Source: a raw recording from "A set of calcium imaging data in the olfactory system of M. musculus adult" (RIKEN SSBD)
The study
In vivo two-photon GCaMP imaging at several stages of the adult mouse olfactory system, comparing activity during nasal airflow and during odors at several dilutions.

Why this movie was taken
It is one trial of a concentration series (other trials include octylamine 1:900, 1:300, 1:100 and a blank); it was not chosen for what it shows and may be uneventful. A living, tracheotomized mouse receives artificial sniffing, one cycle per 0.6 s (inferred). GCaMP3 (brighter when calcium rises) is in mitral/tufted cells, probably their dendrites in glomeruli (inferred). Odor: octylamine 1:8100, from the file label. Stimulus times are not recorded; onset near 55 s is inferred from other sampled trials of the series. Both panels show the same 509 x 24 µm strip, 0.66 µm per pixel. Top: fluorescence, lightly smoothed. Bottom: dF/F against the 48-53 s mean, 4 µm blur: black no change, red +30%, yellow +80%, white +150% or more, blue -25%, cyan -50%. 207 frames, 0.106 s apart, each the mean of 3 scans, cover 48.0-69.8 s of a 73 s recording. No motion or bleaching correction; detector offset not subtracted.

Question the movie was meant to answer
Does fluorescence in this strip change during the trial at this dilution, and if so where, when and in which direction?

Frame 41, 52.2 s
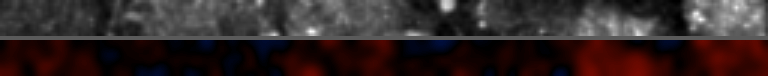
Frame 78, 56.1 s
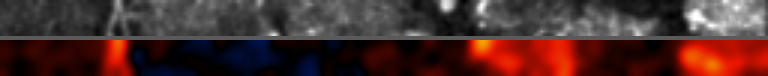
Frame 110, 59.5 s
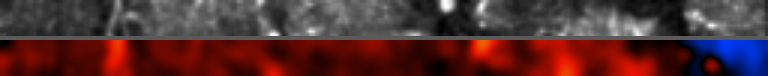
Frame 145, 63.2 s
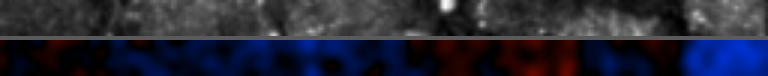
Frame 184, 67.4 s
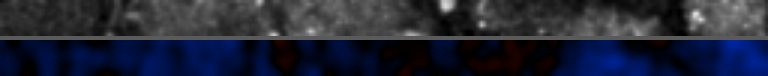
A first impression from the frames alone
Excited and suppressed dendrites coexist in one putative glomerulus. Seen: from about 57.3 to 61.0 s most of the patch lies 10-25% below its pre-odor mean. One or two compact processes inside it stay at or above baseline, as small islands of positive dF/F that hold position and fade by about 61.7 s when the surround recovers. In raw fluorescence a bent process stands out at 55.4-61.0 s, and the ordinary punctate texture returns by about 62.3 s. Known: sister mitral and tufted cells share receptor input but can differ in inhibition and timing. Inference: one cell, perhaps a tufted cell, may stay driven while its sisters are suppressed, or a dendrite of another glomerulus may pass through. If the process is a sister, patch-wide inhibition or receptor fatigue alone would not explain this; cell-specific inhibition or excitability would be needed. The notes used these islands only as evidence against drift.

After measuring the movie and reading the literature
One dendrite brightens while its surroundings dim
In one living mouse, a thin fiber in a patch of the smell center stayed bright during an odor while the surrounding tissue fell below its resting level, in three of four single-trial odor strengths and not in the one trial without odor; whether the fiber belongs to that patch is not known.

What cannot be settled comes first: whether the bright process belongs to the glomerulus it lies in. That needs a z-stack or sparse labelling, and this 24 µm strip offers neither.

What is seen is firm but narrow: one process, one patch, one mouse, one trial per dilution. From 57.5 to 61 s at 1:8100 the process lies 77% above its pre-odor level, the patch neuropil 35% below, and a ring beside the process 19% below. Process up and neuropil down, each by more than 10%, holds in 18 of 18 sniff-long windows across three of four odor trials, and in none at 1:100 or in the blank. At 1:100 the process rises 98% but the neuropil barely moves. The first reader's islands are therefore real, and larger than the blurred display showed. Drift is below a tenth of a pixel, baseline choice does not matter, and subtracting surrounding light strengthens the contrast. The stated refutation, that the islands follow the surround, fails.

In maps the islands look like parts of one branching structure. Sniff-to-sniff residuals did not confirm this: the tail is positively correlated with the process in only one of four odor trials. I therefore claim only that they look continuous.

Sniff phase bears on ownership. Before odor, the process is 3-16 degrees from the patch neuropil in five of five movies; three more distant parts of the strip are 27-72 degrees off. During odor it leads the excited mid-strip glomerulus in four of four odor trials, though the interval at 1:8100 touches zero. Against a sister cell: the pre-odor offset from neuropil is itself reliable in two of four odor trials, the resting light there may be mostly neuropil, a neighboring region shares the patch's phase, and residuals follow the mid-strip glomerulus in three of four odor trials. I put a sister dendrite at about one half and a crossing process at about two fifths.

If it is a sister, uniform inhibition or receptor fatigue is not enough; inhibition or excitability must differ between cells. This mechanism, and the cell type, are untested. Opposite, concentration-dependent responses of sister mitral/tufted cells are already known from spikes, and diverse timing from imaging. What may be new is only the side-by-side view within one patch. The likely source paper could not be opened, so it may already show this.

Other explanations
1) Dendrite of another glomerulus, or another labelled cell, crossing the patch: about 42%. For: it reaches the border and leaves the strip; its slow envelope correlates 0.82-0.95 with the mid-strip glomerulus and the distant fine process in the three trials printed, no less than with its own border spot in one of them; sniff-to-sniff residuals correlate with the mid-strip glomerulus at 0.00, 0.33, 0.51, 0.54. Against: it leads that glomerulus in phase. If it came from g200 it would also oppose its own glomerulus at 1:300 and 1:100 (g200 -20%, -33%).
2) Two abutting glomeruli: about 5%. Against: suppressed pixels on both sides of a 4-5 µm process at 3 dilutions.
3) Drift, focus, scattered light, display blur, frame averaging: under 3%. See tried_and_rejected.
4) Patch-wide receptor fatigue or inhibition alone: does not explain a driven sister; remains possible for the surround if the process is foreign.

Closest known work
Nearest, PMC5890244 (opened in passages): sister M72 mitral/tufted cells in awake mice show excitatory and inhibitory, concentration-dependent spike responses. Same: opposite signs within one glomerular unit. Left as new: a driven process and suppressed neuropil imaged side by side in one patch, if the process is a sister; otherwise nothing is new in principle.
PMC6597857 (opened in passages): diverse timing among sister tufted cells, calcium imaging, artificial inhalation; suppression rare. Differs: timing and somata, not opposite-sign dendrites.
PMC11908152 (opened in passages): whole mitral/tufted glomeruli excited, suppressed or non-monotonic with concentration.
PMC12236928 (opened in passages): later-activated mitral/tufted cells suppressed by earlier-activated glomeruli.
PMC4972542 (opened in passages): different lateral inhibition of mitral and tufted cells.
PMC3208311 (sister mitral cells): tried, not openly available.
PMC8059884, PMC3610170: opened by keyword, nothing on sister-cell sign found.

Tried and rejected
Could processing have made it? Display blur shrinks it; unblurred pixels show it larger. Averaging 3 scans smooths time only and cannot give opposite signs over 3.5 s. The excerpt's baseline choice does not matter (18/18 with 48-53 s or 51-54.8 s). Single optical plane and narrow strip: a foreign process within the plane's axial depth could appear embedded; not excluded. Drift at most 0.08 px. Neuropil subtraction enlarges the effect. Blank shows slow dimming of both parts alike.
Test that did not support my earlier "one continuous structure": sniff-to-sniff residuals of process versus tail correlate +0.44, -0.46, -0.15, -0.17, and versus border spot +0.47, -0.01, +0.47, +0.37. Sniff phases do agree (process minus border spot 0 to 7 degrees in size, tail up to 17). Continuity is thus seen in maps only. Phase as proof of ownership: suggestive only. Parts of checks were cut at the print limit; checks gave the missing phase and g200 values.

